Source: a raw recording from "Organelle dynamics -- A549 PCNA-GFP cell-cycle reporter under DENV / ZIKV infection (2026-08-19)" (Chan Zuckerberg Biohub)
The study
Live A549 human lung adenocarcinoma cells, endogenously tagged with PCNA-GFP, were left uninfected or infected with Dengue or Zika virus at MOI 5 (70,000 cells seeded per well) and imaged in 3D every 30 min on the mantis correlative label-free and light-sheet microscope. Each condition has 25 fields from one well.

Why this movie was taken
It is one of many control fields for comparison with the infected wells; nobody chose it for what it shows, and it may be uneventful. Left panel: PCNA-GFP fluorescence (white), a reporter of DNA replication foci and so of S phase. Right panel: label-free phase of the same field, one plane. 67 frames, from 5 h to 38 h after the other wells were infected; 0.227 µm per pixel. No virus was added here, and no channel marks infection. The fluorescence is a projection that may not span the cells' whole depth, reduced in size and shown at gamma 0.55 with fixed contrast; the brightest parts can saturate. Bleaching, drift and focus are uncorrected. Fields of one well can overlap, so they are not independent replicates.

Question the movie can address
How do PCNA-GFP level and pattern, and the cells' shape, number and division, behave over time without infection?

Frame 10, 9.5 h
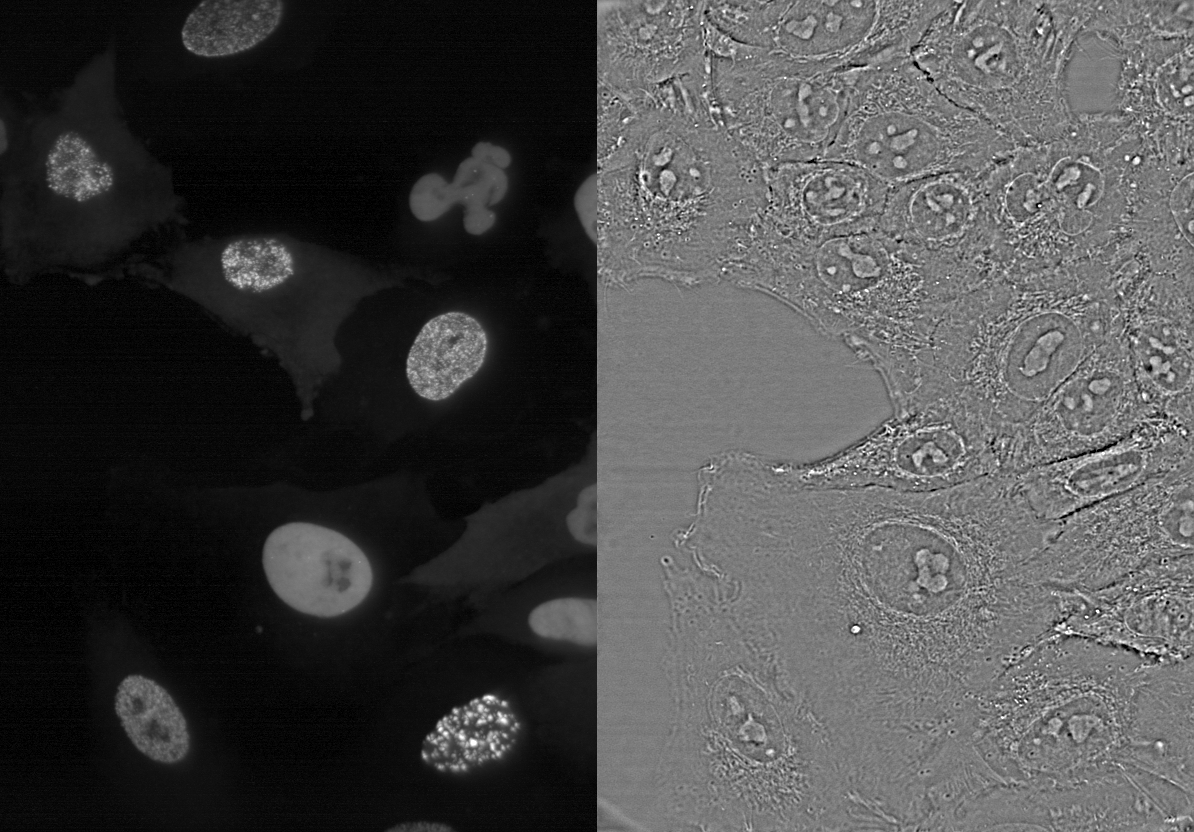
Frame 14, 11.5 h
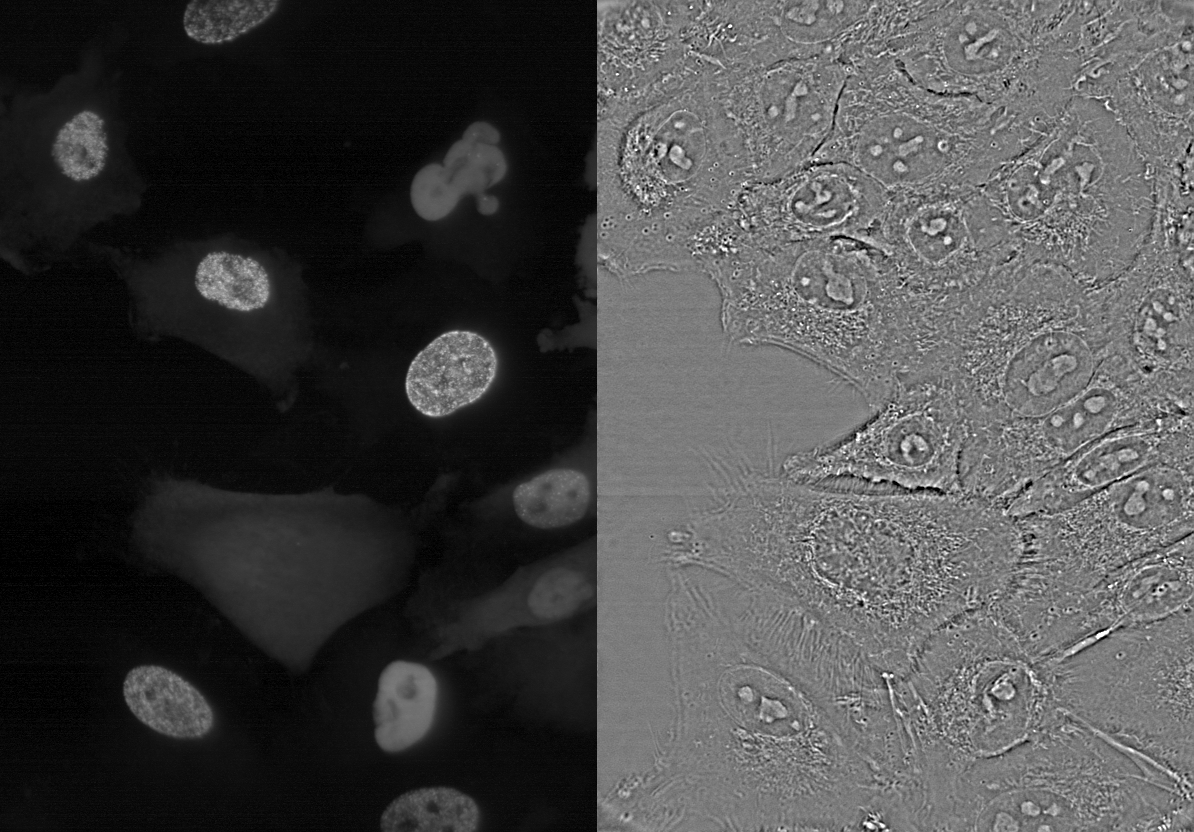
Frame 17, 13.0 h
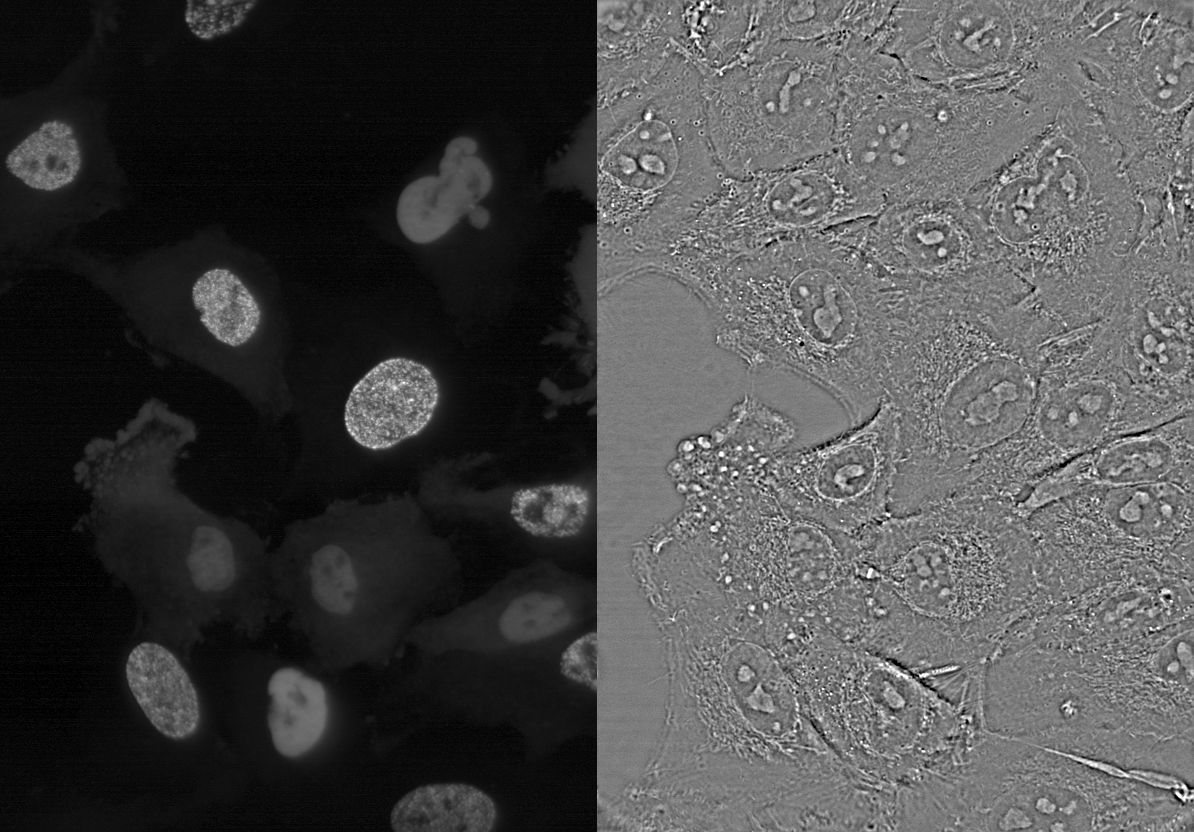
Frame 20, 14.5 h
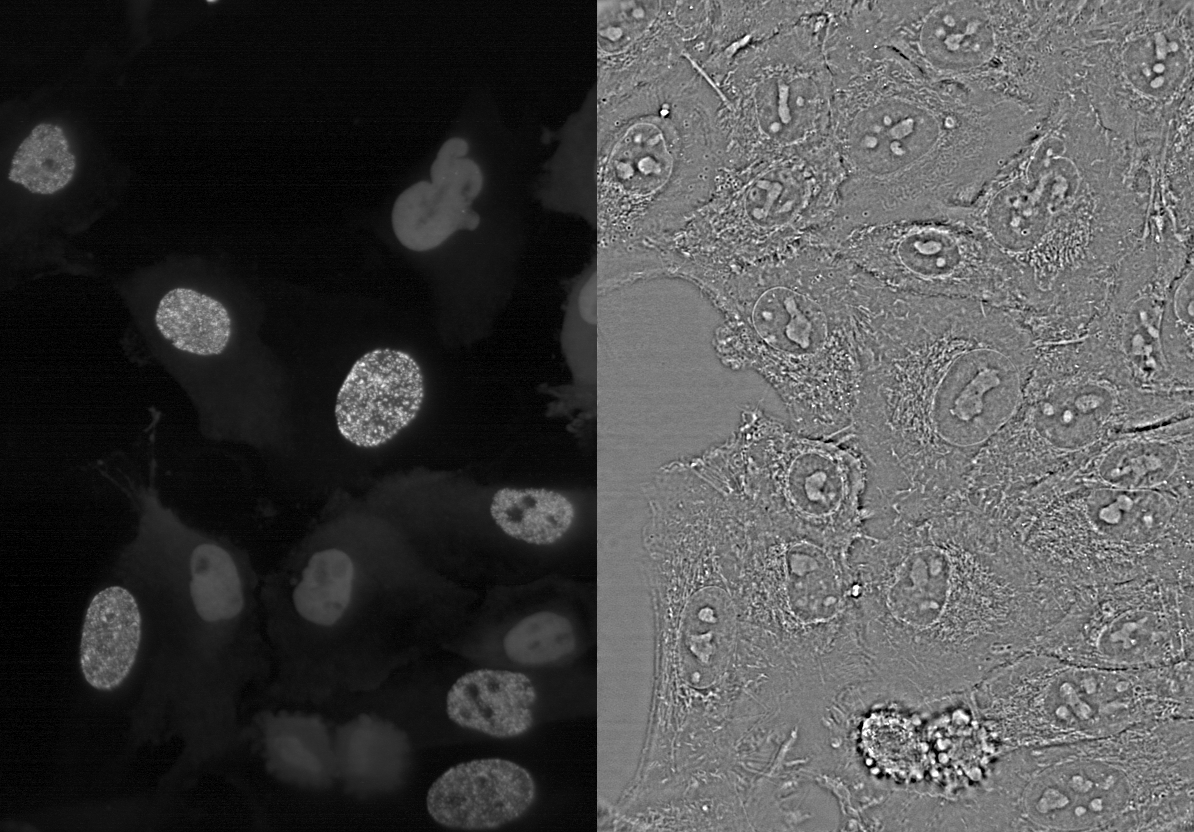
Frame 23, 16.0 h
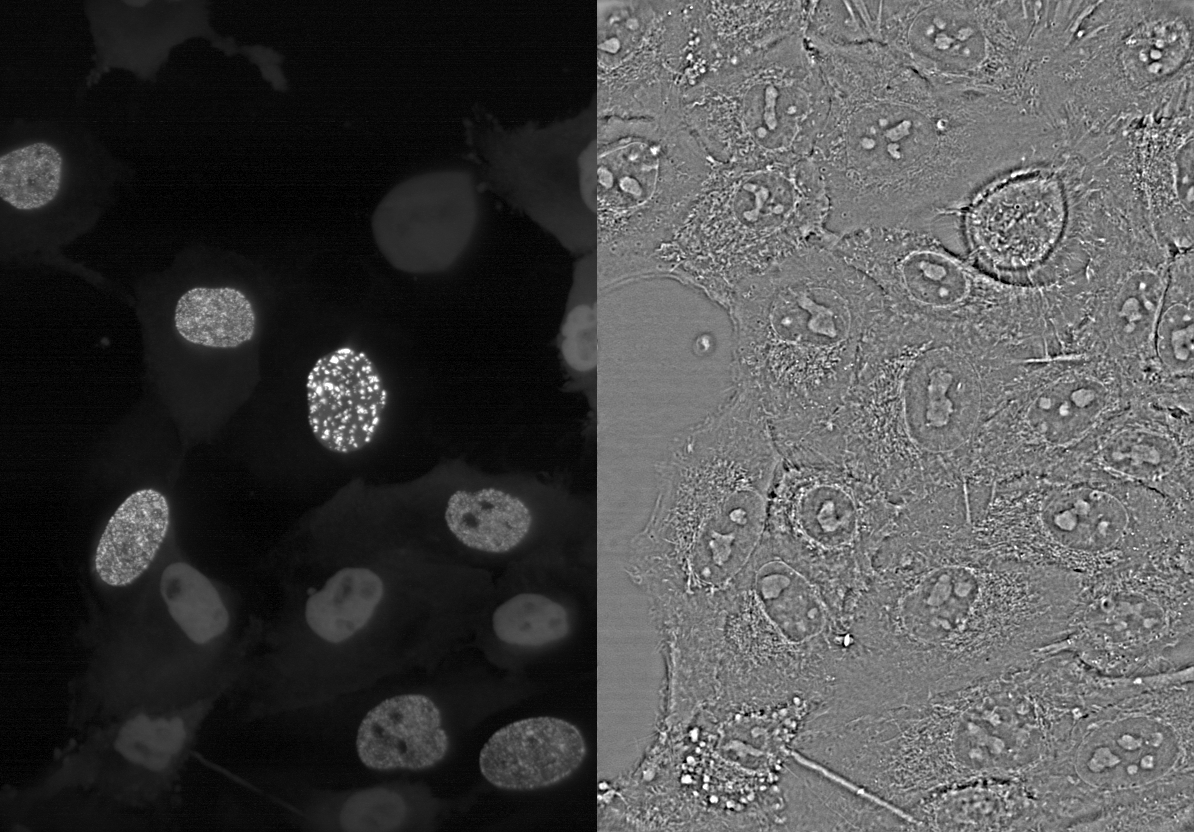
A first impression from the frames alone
G2 seems to lengthen late in the recording. Seen, using the notes' timings: six of seven early divisions (breakdown at 10.5-26 h) came about 1.5-3.5 h after the last S-phase foci; the lobed cell was the exception at 6.5-7 h. The later tagged cells took longer: about 4 h (bottom cell, 31.0 h), 3.5-4 h (right-of-centre, 33.0 h), 4.5-5 h and 6.5 h (the first-pair sisters, 37-38 h). The bright upper-left cell stayed smooth for about 6 h before leaving. Right-censoring would favour short late G2s, so it does not explain the trend. Inference: cumulative light dose, replication damage carried into G2, crowding or nutrient depletion. Chance and family effects remain possible because the numbers are small and two late cells are sisters. It matters because a time-dependent G2 delay in controls could be mistaken for a viral effect.

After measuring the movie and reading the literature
Late G2 lengthening: seen in one field only
In this control field the few cells that finished copying their DNA late did tend to wait longer before dividing, but none of three other control fields with enough cells to judge showed this on the same clock, so it is not a general slowing, though a local effect or chance cannot be told apart.

The decisive tests of cause, fewer exposures and damage stains, do not exist here, and I did not measure density. What could be tested is whether the trend repeats: it did so in 0 of 3 testable control fields.

PCNA times G2 well. Large foci vanish at the end of S, the nucleus turns smooth, and PCNA disperses at nuclear-envelope breakdown. I timed detected S exits in the main movie and four other control fields with a granularity score and checked events by eye.

In the main movie the reader's direction holds. Seven of eight cells leaving S before 24 h spent 2.5-4 h in G2, the lobed cell 6.5 h. The four completed later ones took 4, 5, 5 and 6.5 h, and a fifth stayed smooth at least 6.5 h before leaving view. Rank correlation is 0.65 (p = 0.022, n = 12). With censored cells, Cox gives p = 0.18; with both sisters dropped, p = 0.10. Without the lobed cell the trend is stronger (0.85) and survives both checks.

The proposed general delay is not supported. In 27 completed G2s from the other fields, on the same clock, later S exit did not go with longer G2 (rho -0.09; Cox HR 1.018). Half of the early ones there (7 of 14) lasted 5 h or more, but only 2 of 13 late ones. Restricting to exits with at least 10 h of follow-up gives rho 0.09. Power was moderate, 53-74%, so a small well-wide drift remains possible.

I favour chance ordering within a broad distribution, with two sisters among four late cells, at about 65%. High G2 variability and sister similarity are established in other lines (PMC6423720). Evidence against me: with the lobed cell set aside, this field differs from the others at p = 0.036, and the trend does not depend on the sisters. A local cause therefore stays at about 20%.

Could the data form produce it? The projection may miss foci outside its depth, which would bring S exit forward and lengthen G2; strips show foci clearing across the whole nucleus within one or two frames, and the result is stable at thresholds 0.10-0.20 but lost at 0.08. Thirty-minute sampling gives +/-0.5 h, against a 1.5 h contrast. Edge-cut nuclei add uncertainty. No averaging was involved.

No source paper exists. Light-induced mitotic delay is known (PMC12738901) but is not shown here. The practical point is narrow: one field holds about ten G2s and can show a convincing trend that its neighbours lack, so viral comparisons should pool fields.

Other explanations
1. Effect local to this field (crowding as the gap closes, local damage), about 20%. For: interaction p = 0.036 without the lobed cell. Against: p = 0.12 with it; one field. Local density was not measured.
2. Well-wide time-dependent delay (light, medium), about 7%. For: the main field. Against: the other fields' slope is -0.03 h/h (95% CI -0.106 to +0.046), below both main-field slopes (0.066 with and 0.098 without the lobed cell). Limits: power for slopes of 0.08-0.098 was only 53-74%; completed-only slopes are biased down by right-censoring (the 1.0 h G2 at 36 h can only be short), and two long censored cells exist (at least 7 h from 31 h; the giant nucleus at least 17.5 h from 20.5 h). Cox, which handles censoring, is still flat. Equal dose per field is assumed.
3. Replication damage or another property inherited by the sister pair, about 5% as the main cause. Sisters 6.5 and 5.0 h, mother 3.0 h; no damage marker.
4. Measurement artefact, about 3%: fails only at threshold 0.08.
Truncation: sorting by breakdown time, as the reader did, excludes long G2s early; sorting by S exit removes this and the trend stays. Right-censoring acts against the trend, as the reader said.

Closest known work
Nearest: PMC6423720 (Chao 2019; opened, passages read). Same: live single-cell phase durations; G2 highly variable within a cell type and correlated between sisters. Differs: RPE, U2OS and H9 cells; in the passages read no test of G2 against recording time; aphidicolin left G2 unchanged while S-phase DNA damage lengthened it. Left as new: only a single-field trend that does not repeat.
PMC5464964 (opened, passages read): endogenous mRuby-PCNA; same granularity and dispersal criteria for S/G2 and M.
PMC12738901 (PhotoFiTT; opened, passages read): light delays mitotic rounding by dose and wavelength, at 475 nm mainly at high dose; an imposed dose, not drift in controls.
PMC8718804 (opened, passages read): mitotic duration an insensitive readout of blue light in PC3 cells.
PMC10620154 (abstract only): light prolongs mitosis, not G2.
A search for G2 drift in long unperturbed recordings found nothing matching.

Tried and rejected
Not run: local density against G2; the remaining 20 control fields; unlit or low-light controls and damage stains (no such data); Dengue field (five-movie limit).
Exits missed by the linker were searched for and ambiguous ones viewed. Excluded: one overlapping nucleus (other2 track 17; including it at about 2.25 h gives rho -0.15 for the other fields), one dying cell (other4, about frame 53), duplicate detections. The giant nucleus with its satellite in other3 was counted once. The rounded cell at the left edge at about 31 h is not the bright tagged cell, whose nucleus is still smooth as it leaves.
A mistake in my first draft is corrected: the other fields' slope interval lies below both main slopes, not only the larger one.
Side observation: in one Zika field eight G2s, exits 7.5-23.5 h, lasted 1.5-4 h (mean 2.2) against 4.1 h for 21 control G2s with exits 7-24 h (p = 0.002). One field of another well, cells possibly related, no infection marker: not attributable to virus.

